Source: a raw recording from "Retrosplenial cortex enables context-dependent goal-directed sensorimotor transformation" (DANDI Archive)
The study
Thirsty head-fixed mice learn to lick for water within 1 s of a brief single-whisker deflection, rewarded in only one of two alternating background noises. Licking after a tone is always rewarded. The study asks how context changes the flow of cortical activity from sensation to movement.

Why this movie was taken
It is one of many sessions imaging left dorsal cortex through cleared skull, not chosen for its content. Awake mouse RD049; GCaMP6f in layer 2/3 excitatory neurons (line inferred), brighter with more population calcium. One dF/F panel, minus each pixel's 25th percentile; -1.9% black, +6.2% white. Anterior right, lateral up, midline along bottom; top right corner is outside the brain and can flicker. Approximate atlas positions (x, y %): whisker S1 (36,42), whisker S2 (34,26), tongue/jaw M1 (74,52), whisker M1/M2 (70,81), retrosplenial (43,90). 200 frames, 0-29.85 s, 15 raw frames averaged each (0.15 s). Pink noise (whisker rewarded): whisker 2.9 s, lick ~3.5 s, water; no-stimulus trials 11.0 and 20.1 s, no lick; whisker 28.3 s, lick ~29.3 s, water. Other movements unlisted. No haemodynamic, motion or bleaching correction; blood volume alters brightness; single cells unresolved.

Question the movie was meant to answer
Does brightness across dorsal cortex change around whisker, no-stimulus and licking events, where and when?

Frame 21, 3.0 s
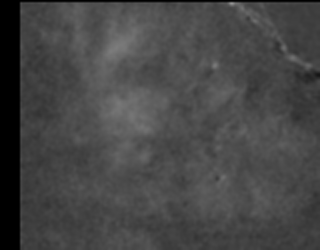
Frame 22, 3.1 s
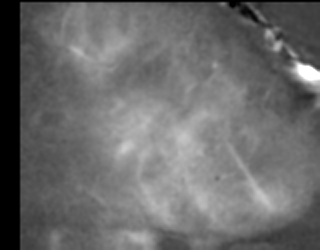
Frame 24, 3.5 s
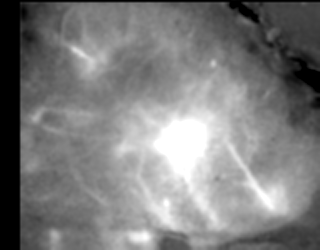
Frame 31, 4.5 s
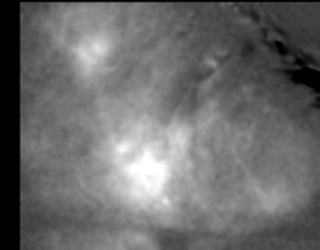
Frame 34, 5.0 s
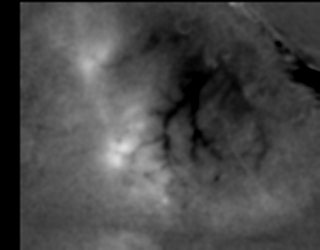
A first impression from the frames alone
Different lick delays split the response: limb sequence and whisker S1 dip follow the deflection, face peak follows the lick. Seen: the reported licks come about 0.6 s and 1.0 s after the deflection. The forelimb focus appears 0.3-0.4 s after both deflections. Whisker S1 is lowest about 0.8-1.0 s after both. The strong hindlimb/trunk focus comes about 1.6 s after both (4.5 and 29.9 s), but about 1.0 s and 0.6 s after the licks. Tongue/jaw and face cortex instead peak about 0.25 s after both licks. Inference: limb recruitment may be a stereotyped body reaction to the whisker rather than part of licking. Limits: two trials, lick times approximate, the first trial also has an earlier hindlimb pulse at 3.8-3.9 s, and the recording ends during the second hindlimb rise.

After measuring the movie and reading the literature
Paw-area activity can precede the reported lick
In two rewarded trials of one mouse the paw-area brightness rose about 0.3 s after a whisker touch although the reported licks came 0.6 and 1.0 s after it, but similar bursts occur without any touch, so ordinary body movement is the likeliest, untested, cause.

Does a thirsty mouse's limb cortex follow the touch on its whisker, or the lick that comes after? In this clip the reported licks fall about 0.6 and 1.0 s after two deflections, which allows a test with one pair of trials. Limb video, jaw traces and corrected full-session data, which would decide the cause, are not available here.

What is seen: the forelimb focus reaches half height at 0.30 and 0.34 s, before both reported licks, and the pair aligns best with no lick shift. The whisker S1 dip also matches, at 1.06 and 1.00 s. The tongue-jaw motor maximum falls 0.32 s after both licks, but tongue-jaw sensory cortex does not share that timing, and both rise well before the second lick. The hindlimb match is not established, because trial 1 has two similar peaks and the clip ends during the second rise.

How far does it go? The early forelimb rise is unusual for its clip in 6 of 7 rewarded whisker trials, and precedes the reported lick in 5 of 7. That does not make it independent of the lick: without the main movie the slope is too uncertain to tell (-0.70 +- 1.07). In the other mice the S1 dip moves with the lick (1.27 +- 0.50), against the proposal.

What might cause it? The brain edge is displaced in one frame before both licks, and a similar edge step with a forelimb burst appears at 14.4 s without a listed stimulus. Bursts occur without deflection in all five GCaMP movies, and neither of two same-mouse unrewarded whisker trials has an unusual rise. I infer a general body movement that the touch can start. Early lick preparation remains a real alternative, since spout contact may follow the first jaw movement.

Could processing have made it? Averaging to 0.15 s frames limits timing to about one frame, display clipping hides the first forelimb peak, the excerpt truncates the second hindlimb rise, and each pixel's baseline was taken within the clip. These do not readily create a focal rise before the lick. Uncorrected blood and tissue motion can: the GFP movie has slow bursts up to 5% in the same place, and one catch trial rises 2.07%, though its whisker trial does not (0.18%).

The nearest paper opened, PMC8285666, already ascribes limb/trunk and wider delay activity after a whisker cue largely to preparatory movement. What remains new is one two-trial example.

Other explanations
1. Early lick preparation or intended action. For: the paper's mean jaw opening starts at 103 ms in rewarded whisker trials, its lick latency is spout contact, and tjM1 half-rises at 0.36 and 0.50 s in the pair. Against: contact 0.4 s later did not delay the forelimb. Jaw traces are not available here, so not excluded. About 25%.
2. Whisker-specific stereotyped limb sequence (first reader). Against: bursts without deflection in all 5 GCaMP movies, no unusual rise in 2 of 2 unrewarded whisker trials, variable hindlimb timing. About 5-10%.
3. Blood or motion signal. For: uncorrected data, edge steps, bright and dark vessels; the GFP movie also has forelimb-ROI bursts, 4 by the same threshold and up to 5.0%, and one GFP catch trial has a rise of 2.07% that survives in part (0.72%) after mean removal. Against: the GFP whisker-lick trial has no early rise (0.18%), and in main the rises keep 2.9-3.3% after mean removal. About 5-10% as the whole account of the fast rise; more for dips and late peaks.
4. Chance. For trial pairing, only two trials; similar or better segments exist elsewhere in the clip for forelimb and S1.
The percentages for causes are judgements; chance concerns timing and may overlap any of them.

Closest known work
Nearest: PMC8285666 (opened in passages). Same laboratory, whisker-cued licking, widefield calcium; limb/trunk and orofacial areas rise in the delay before licking, and widespread delay activity is attributed largely to preparatory movements. Differs: imposed delay, averages, no limb onset against lick latency. Left as new: only a single-mouse, two-trial example in which forelimb onset stays put while reported lick contact shifts by 0.4 s.
PMC9905016 (opened in passages): sounds evoke stereotyped body movements that predict V1 activity; same logic, other stimulus and area.
PMC13326863 (opened in passages): near-identical spontaneous and sound-triggered whisking with whole-body twitches; auditory cortex.
PMC13313688 (source, opened in passages): same data, first 120 ms.
PMC6859494 (not opened, abstract): early whisker S1 stimulus coding, tjM1 licking coding.
PMC7901152 (not opened, abstract): sensory and motor activity in S1, whisker motor cortex and ALM; no limb result in its abstract.

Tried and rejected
Not runnable here: limb/body video, jaw traces, registered or haemodynamically corrected data, full-session regression.
Run, against the first reader: S1 dip time moves with the lick when pooled (slope 0.57 +- 0.20; without main 1.27 +- 0.50). tjM1 peak is not lick-locked across mice (0.48 +- 0.51; SD 0.33 s from either event), and hindlimb peak is uninformative (1.04 +- 0.71). tjM1 onset slope 0.35 +- 0.09 becomes 0.02 +- 0.39 without main.
Run, against my first version: forelimb slope without main is -0.70 +- 1.07, and RD052 is not an early-rise case. I dropped the claim that forelimb timing is independent of the lick across mice. One RD039 trial (12.5 s) started from an already raised forelimb baseline.
Mean-signal removal left forelimb and S1 alignment (r 0.88, 0.90) but cut hindlimb to 0.59. A first pooled script stopped with an error.

